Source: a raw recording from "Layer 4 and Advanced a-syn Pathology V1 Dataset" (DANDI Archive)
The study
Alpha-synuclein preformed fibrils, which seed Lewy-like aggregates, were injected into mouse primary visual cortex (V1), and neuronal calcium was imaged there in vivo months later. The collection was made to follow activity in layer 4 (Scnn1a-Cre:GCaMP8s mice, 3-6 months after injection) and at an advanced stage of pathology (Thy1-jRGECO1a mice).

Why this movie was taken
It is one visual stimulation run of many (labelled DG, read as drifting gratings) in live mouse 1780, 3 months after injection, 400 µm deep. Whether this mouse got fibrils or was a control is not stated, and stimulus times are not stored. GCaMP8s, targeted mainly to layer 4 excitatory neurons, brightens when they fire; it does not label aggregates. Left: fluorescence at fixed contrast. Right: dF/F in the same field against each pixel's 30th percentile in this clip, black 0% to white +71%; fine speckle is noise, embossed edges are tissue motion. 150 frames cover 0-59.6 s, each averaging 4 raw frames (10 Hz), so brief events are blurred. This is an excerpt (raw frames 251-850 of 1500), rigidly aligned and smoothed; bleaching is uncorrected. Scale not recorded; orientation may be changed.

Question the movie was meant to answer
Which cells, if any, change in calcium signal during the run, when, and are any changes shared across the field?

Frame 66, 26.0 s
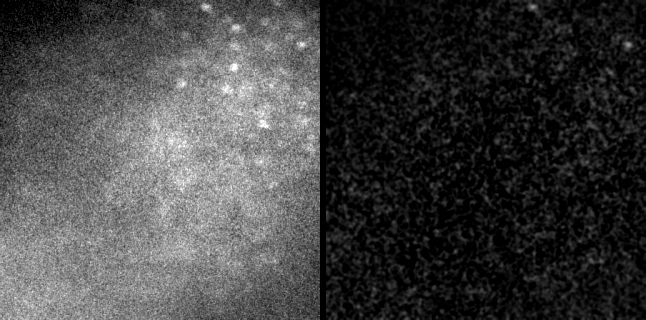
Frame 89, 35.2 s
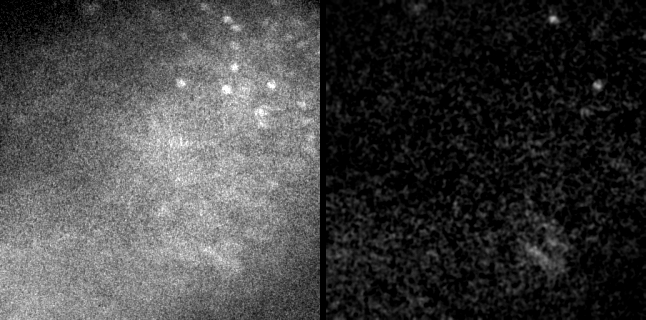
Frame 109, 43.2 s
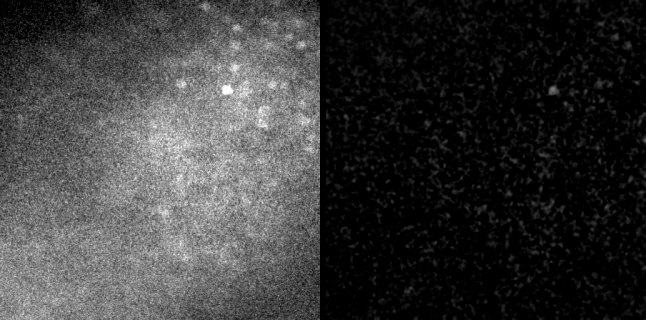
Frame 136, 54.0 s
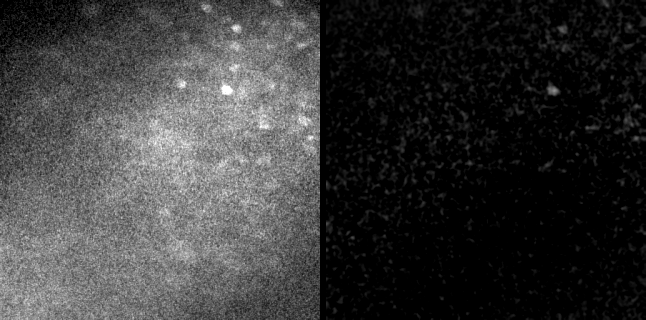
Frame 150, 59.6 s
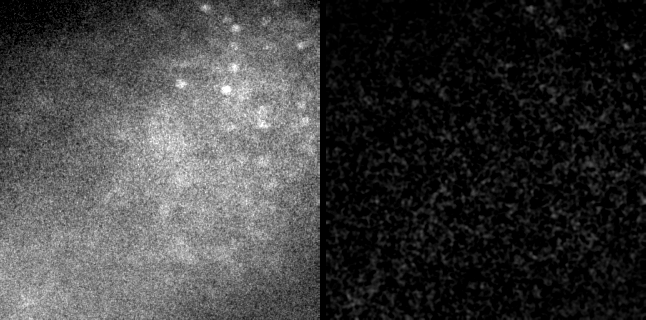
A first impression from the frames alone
A nearly silent soma is recruited late and its episodes tend to grow. Seen: the kymograph shows almost nothing at this soma for about 41 s except a weak event near 21 s, then compact episodes near 42, 46, 50 and 53-56 s, with the last the brightest and longest (the 46 s episode is weaker than its neighbours). The soma is bright and sharp in fluorescence from the start, so entering the focal plane is unlikely to explain it. Inference: recurring drive that was previously ineffective became effective, through a change in state, inhibition, intrinsic excitability or stimulus. The clip ends before recovery, and fibril status is unknown, so no link to pathology can be made.

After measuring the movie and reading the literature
A quiet visual neuron joins a 4-second rhythm late
One bright nerve cell in the mouse visual cortex stays almost silent for about 42 seconds and then flashes roughly in step with a 4-second rhythm that the tissue had shown from the start, but many cells are active only in short windows, also in a recording labelled spontaneous, so this is probably ordinary selective or slowly varying activity.

What cannot be tested comes first: stimulus times, behaviour, injection group and later raw frames are missing, so the cause is open.

The first reader's description holds for this one soma (x=226, y=88). It is bright from the start but nearly silent until about 42 s, apart from a small event at 21 s, and then has bouts peaking near 43, 46, 50 and 55-56 s. Per-cycle means are at most 0.01 in 10 complete early cycles, then 0.084, 0.139, 0.154, 0.325 and 0.154. It grows over four cycles and falls in the fifth; by peaks the second bout is already smaller. The largest values are clipped lower bounds.

Focus or motion is unlikely to be the main cause: late inactive frames match early ones, residual shifts stay at or below 0.7 px, and an unclipped edge ring confirms the onset. A small focus contribution to amplitude remains possible, since the signal correlates 0.40 with the template score.

The addition is a shared clock. The field brightens about every 4 s, at a similar phase in five of five grating runs (p=0.014). In single cells, 4 s power is high in 15 of 25, 15 of 29, 47 of 104, 14 of 69 and 114 of 194 active cells in grating runs, against 4 of 82 in the one spontaneous run. I infer the grating cycle. After 41 s the soma follows it modestly (bout-shuffle p=0.017, field correlation p=0.036), with two peaks off phase. So "recurring drive" is supported.

That the drive "became effective" is not shown. A selective cell should ignore most gratings, and 12 of 16 active cells here put at least 80% of their activity into 18 s. But 42 of 60 cells in the spontaneous run do the same, trial patterns did not align between the two same-mouse 3-month runs, and three of four windowed neighbours examined lack the 4 s rhythm. Stimulus order and slow state are therefore left about equally likely.

Cells with long silence and several events occur in four of five other movies. Averaging and excerpting blur timing and hide the outcome, and the baseline and zero floor may hide weak early activity; none of these would produce the late bouts.

No paper for this dataset was found. The nearest opened result is sparse, gain-variable episodes in mouse V1 (PMC8397750); what is left is one layer 4 example on a scale of seconds. A lasting cell-specific switch is possible but unlikely, and nothing links it to fibrils. The stimulus log with raw frames 851-1500 would decide.

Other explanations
1. Feature selectivity with blocked or stepped gratings, about 45%. For: 4 s rhythm in 205 of 421 active cells of grating runs vs 4 of 82 in the spontaneous run; runs of consecutive cycles; a tuning curve sampled in steps could rise then fall. Against: clustering in the spontaneous run, no matching order in the two same-mouse 3-month runs (r=-0.17, a check, weak test without positive control), three neighbours not rhythmic.
2. Slow state or stochastic gain, about 40%. For: clustering without a 4 s rhythm in the spontaneous run. Against: no field-wide change unique to 41 s. Untested: no pupil or running record.
3. Cell-specific lasting change in excitability or inhibition, about 6%. For: rhythm present while the cell was silent. Against: fifth cycle falls to 0.154; on-off windows are common.
4. Focus, motion, bleaching or display as main cause, about 3%. Against: checks. For: small shift change and 0.40 correlation with template score; clipping affects amplitude.
5. Fibril-related abnormality, about 3%. Untestable.
Remaining 3%: unlisted.

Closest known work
Nearest opened: PMC8397750 (passages): mouse V1 layer 2/3 responses to repeated natural movies are sparse episodes, stable in time and variable in gain across weeks. Same: sparse windows, variable gain. Different: natural movies, layer 2/3, weeks. Left as new: only one layer 4 example on a scale of seconds, with cause unknown.
PMC7092962 (opened passages): grating responses by depth, about 90% of layer 4 cells responsive. Different: trial averages.
PMC6971207 (opened passages): layer 4 responses fall within blocks and days of a familiar stimulus. Different: opposite direction.
PMC8643497 (opened passages): raised activity and synchrony in fibril-seeded mice. Different: S1, layer 2/3, 9 months.
PMC8397766 (abstract only): grating responses stable across sessions. PMC5030095 (abstract only): locomotion and layer 2/3 and 4.

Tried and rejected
Focus, drift and bleaching as main cause: rejected. Left-panel brightness: rejected, clipped.
This cell as unusual: rejected; cells with the first 10% of activity after 25 s are 5 of 16, 6 of 13, 19 of 78, 15 of 59, 29 of 154, and 23 of 60 in the spontaneous run.
Activity concentrated in 18 s: 12 of 16, 7 of 13, 54 of 78, 43 of 59, 63 of 154 and 42 of 60 (spontaneous); above the 97.5% block-shuffle limit in 5 of 6 movies, not clearly in the 300 um run (0.54 vs 0.54).
Monotonic growth as a rule: 3 of 53 cells with >=3 events. The earlier detection there counts only three peaks for this soma and skips the smaller second bout.
Population boundaries as proof of blocks: rejected, also in the spontaneous run.
Fixed stimulus order across runs: no match, underpowered.
All windowed neighbours following the 4 s rhythm: rejected.
PROCESSING. The 4-frame average blurs timing and could alias a fast body rhythm into 4 s, but phase agreement across runs makes that unlikely; not tested on raw frames. The 30th-percentile baseline and zero floor can hide weak early activity. The excerpt hides the outcome. ROIs are automatic, from 8-bit clipped movies; the cell was chosen after the fact.

